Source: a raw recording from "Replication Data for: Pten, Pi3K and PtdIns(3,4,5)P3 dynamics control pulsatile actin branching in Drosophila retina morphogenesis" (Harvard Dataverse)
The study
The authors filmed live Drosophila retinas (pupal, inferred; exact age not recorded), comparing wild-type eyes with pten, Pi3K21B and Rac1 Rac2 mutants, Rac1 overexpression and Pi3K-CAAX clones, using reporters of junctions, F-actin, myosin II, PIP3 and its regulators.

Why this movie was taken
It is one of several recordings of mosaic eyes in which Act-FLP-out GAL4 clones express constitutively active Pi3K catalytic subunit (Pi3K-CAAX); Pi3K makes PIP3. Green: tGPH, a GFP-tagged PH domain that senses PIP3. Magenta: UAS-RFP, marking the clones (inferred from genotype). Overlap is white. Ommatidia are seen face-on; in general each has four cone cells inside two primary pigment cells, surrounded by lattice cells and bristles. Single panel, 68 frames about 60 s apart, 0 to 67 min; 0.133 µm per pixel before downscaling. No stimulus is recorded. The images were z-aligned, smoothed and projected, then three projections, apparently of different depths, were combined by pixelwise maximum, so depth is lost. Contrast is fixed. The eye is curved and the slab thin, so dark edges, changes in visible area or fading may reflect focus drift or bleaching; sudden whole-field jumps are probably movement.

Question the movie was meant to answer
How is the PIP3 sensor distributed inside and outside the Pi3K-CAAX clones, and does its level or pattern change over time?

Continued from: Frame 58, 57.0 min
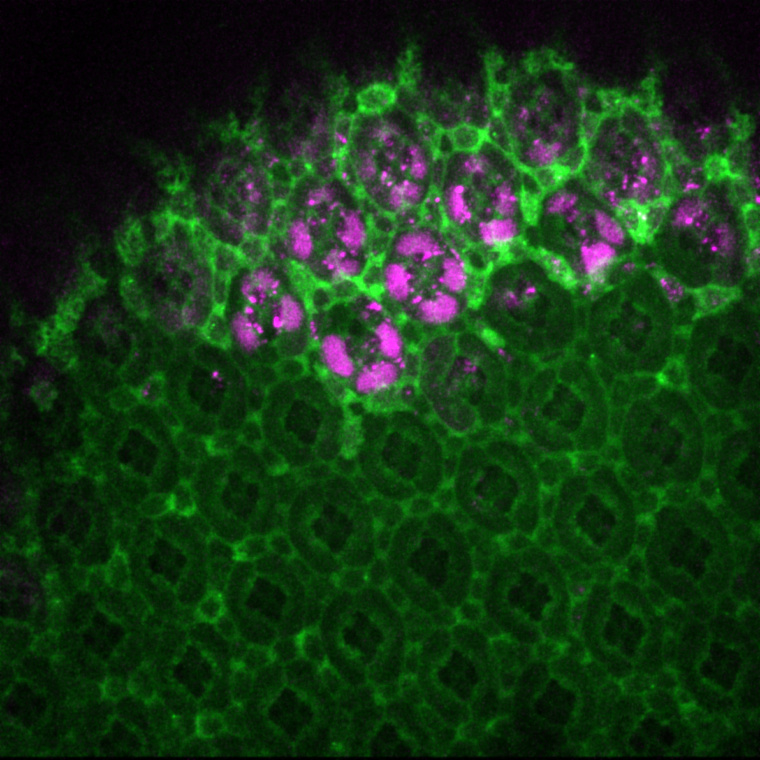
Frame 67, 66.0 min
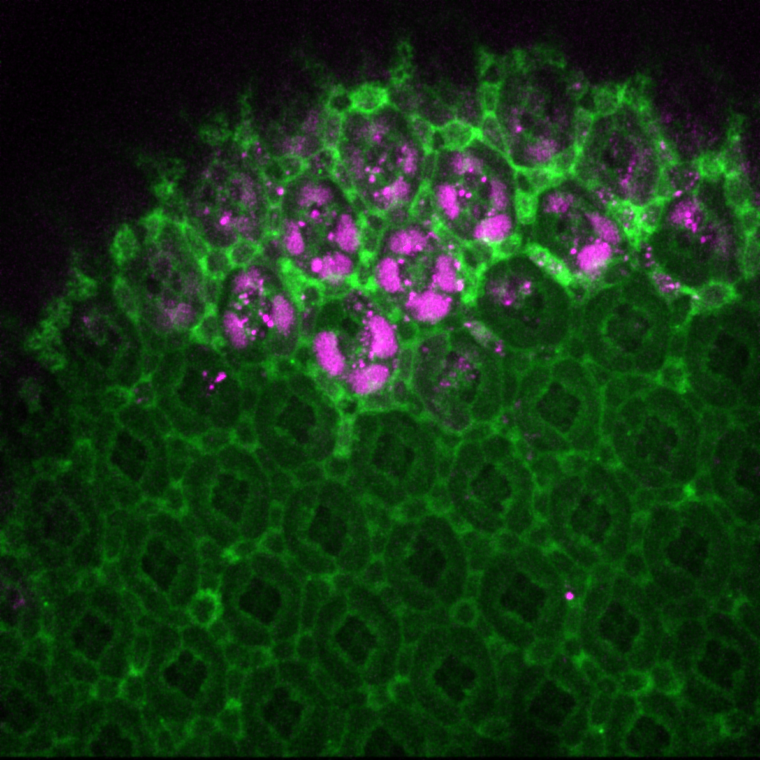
The clone keeps its high-PIP3 state to 66 min, with no shared pulse or spread, but one border lattice cell may be losing PIP3. This is the short cell that narrowed earlier. It stays filled with strong tGPH until about 60 min, then pales to a faint profile by 66 min while its RFP climbs, so it is probably a clone cell. A neighbouring clone lattice cell and the nearby unmarked outlines hold steady, which argues against a field-wide loss of focus. PIP3 may therefore still fall despite constant Pi3K, perhaps through Pten or lost apical membrane. The RFP gain also fits a retreating apex that exposes more of the cell body, so this cell may be sampled at a different level.

In the unmarked lattice, one small round cell, probably of a bristle group, keeps its tGPH ring while several brighter patches weaken, which fits local PIP3 turnover or refocusing.

Far from the clone, a compact RFP spot flickers into view at 59 and 61 min and is steady from 63 min in the same place, without a tGPH rise. It is probably a vesicle or cell fragment entering the slab, not a new clone cell.

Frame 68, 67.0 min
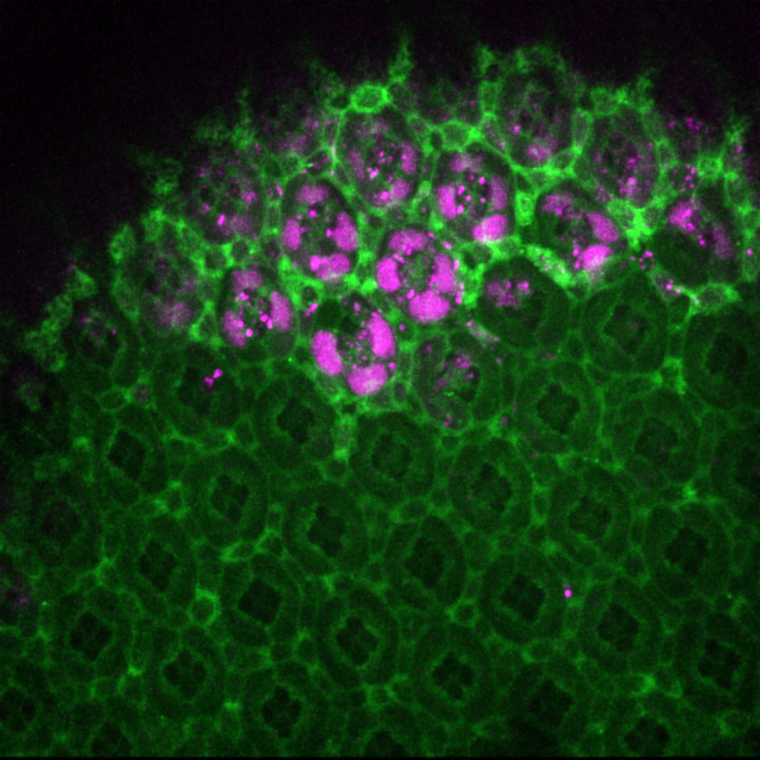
The clone ends the movie still in its high-PIP3 state, with no shared rise or fall in this last minute. The short border lattice cell stays pale with visible RFP, so its loss of tGPH is more than a one-frame flicker, though a lasting change of depth could still explain it. High in the clone, one lattice cell's filled profile opens into a clearer tGPH ring. Its rim stays bright, which suggests a different apical section or shape rather than PIP3 loss.

RFP puncta rearrange around the steady cone cell lobes, as expected of moving vesicles, and the mosaic quartet keeps its unmarked quarter. In the unmarked lattice, the small ringed cell pales slightly while another cell's outline sharpens, too little to call PIP3 pulses.

Over 67 minutes, PIP3 stays high largely within the clone, as expected if each cell's Pi3K and Pten set its own level. Drifting depth leaves unsettled whether Pi3K-CAAX suppresses local fluctuations.

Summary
Pi3K makes PIP3 at the plasma membrane and Pten removes it; elsewhere, PIP3 is linked to Rac-driven actin assembly. In this mosaic retina, clone cells carrying membrane-anchored Pi3K are already in a high-PIP3 state at 0 min: tGPH strongly outlines or fills their lattice cells. Average clone lattice signal changes by only about 3% to 67 min, without a shared pulse or spread. Unmarked ommatidia, clearer from 6 min and extensive by 48 min, keep thin outlines, diffuse tGPH in probable primary pigment cells and dark cone cell centres. The pattern travels with the tissue when the retina shifts at 18 min, so uneven illumination is an unlikely cause. Single cells vary more. In the unmarked lattice, one cell edge brightens and fades repeatedly (peaks near 33, 44 and 57 min), and one contact peaks at 39 to 40 min and fades by 42 min. In the clone, one border cell shortens and then pales between about 60 and 66 min as its RFP rises. RFP puncta move throughout, probably as vesicles, but lattice cells show no clear neighbour exchange.

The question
The movie answers the distribution well and the dynamics partly. tGPH in clone lattice cells is about 1.7 times that in the unmarked lattice once both are in focus (from 40 min), and it drops sharply at the border. This fits cell-autonomous PIP3 production, although a few bright cells lack obvious RFP; two sister recordings show the same step. Marked cone cell lobes carry less tGPH than the lattice but about 1.3 to 1.5 times the pigment cell interiors of an unmarked border ommatidium, so cone cells probably respond too, with depth lost. Over time the overall contrast persists. Brief local pulses are visible in unmarked lattice cells whose surroundings stay sharp. Strong local swings seem somewhat rarer in the clone, but typical local variation is similar in both, and near-saturated display hides peaks in bright clone cells. Whether Pi3K-CAAX suppresses fluctuation is therefore unresolved. Tracked cells with a membrane reference and unsaturated images are needed.

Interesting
First, many clone lattice cells look filled with tGPH as well as rimmed. This could be PIP3-rich apical membrane seen face-on, or more total sensor. Confidence is high in the pattern and low in the cause. Z-stacks with a neutral membrane marker and total-GFP measurements would separate these.

Second, small cells in the unmarked lattice, probably of bristle groups, carry distinct tGPH rings (for example at 48 and 67 min), and one pulses along one edge. They may naturally hold more PIP3 or have denser membrane. Confidence is high in the rings, moderate that the pulse reports PIP3 and low in cell identity. A bristle marker and a PIP3-blind PH mutant would test this.

Third, a tiny round tGPH-rimmed body beside a clone lattice cell persists from about 30 min, condenses at 44 to 45 min and vanishes by 48 min. It may be a large vesicle losing PIP3 or a small cell narrowing. Confidence is high in the event and low in its identity. A membrane marker with faster z-stacks, and endosome markers, would show which.

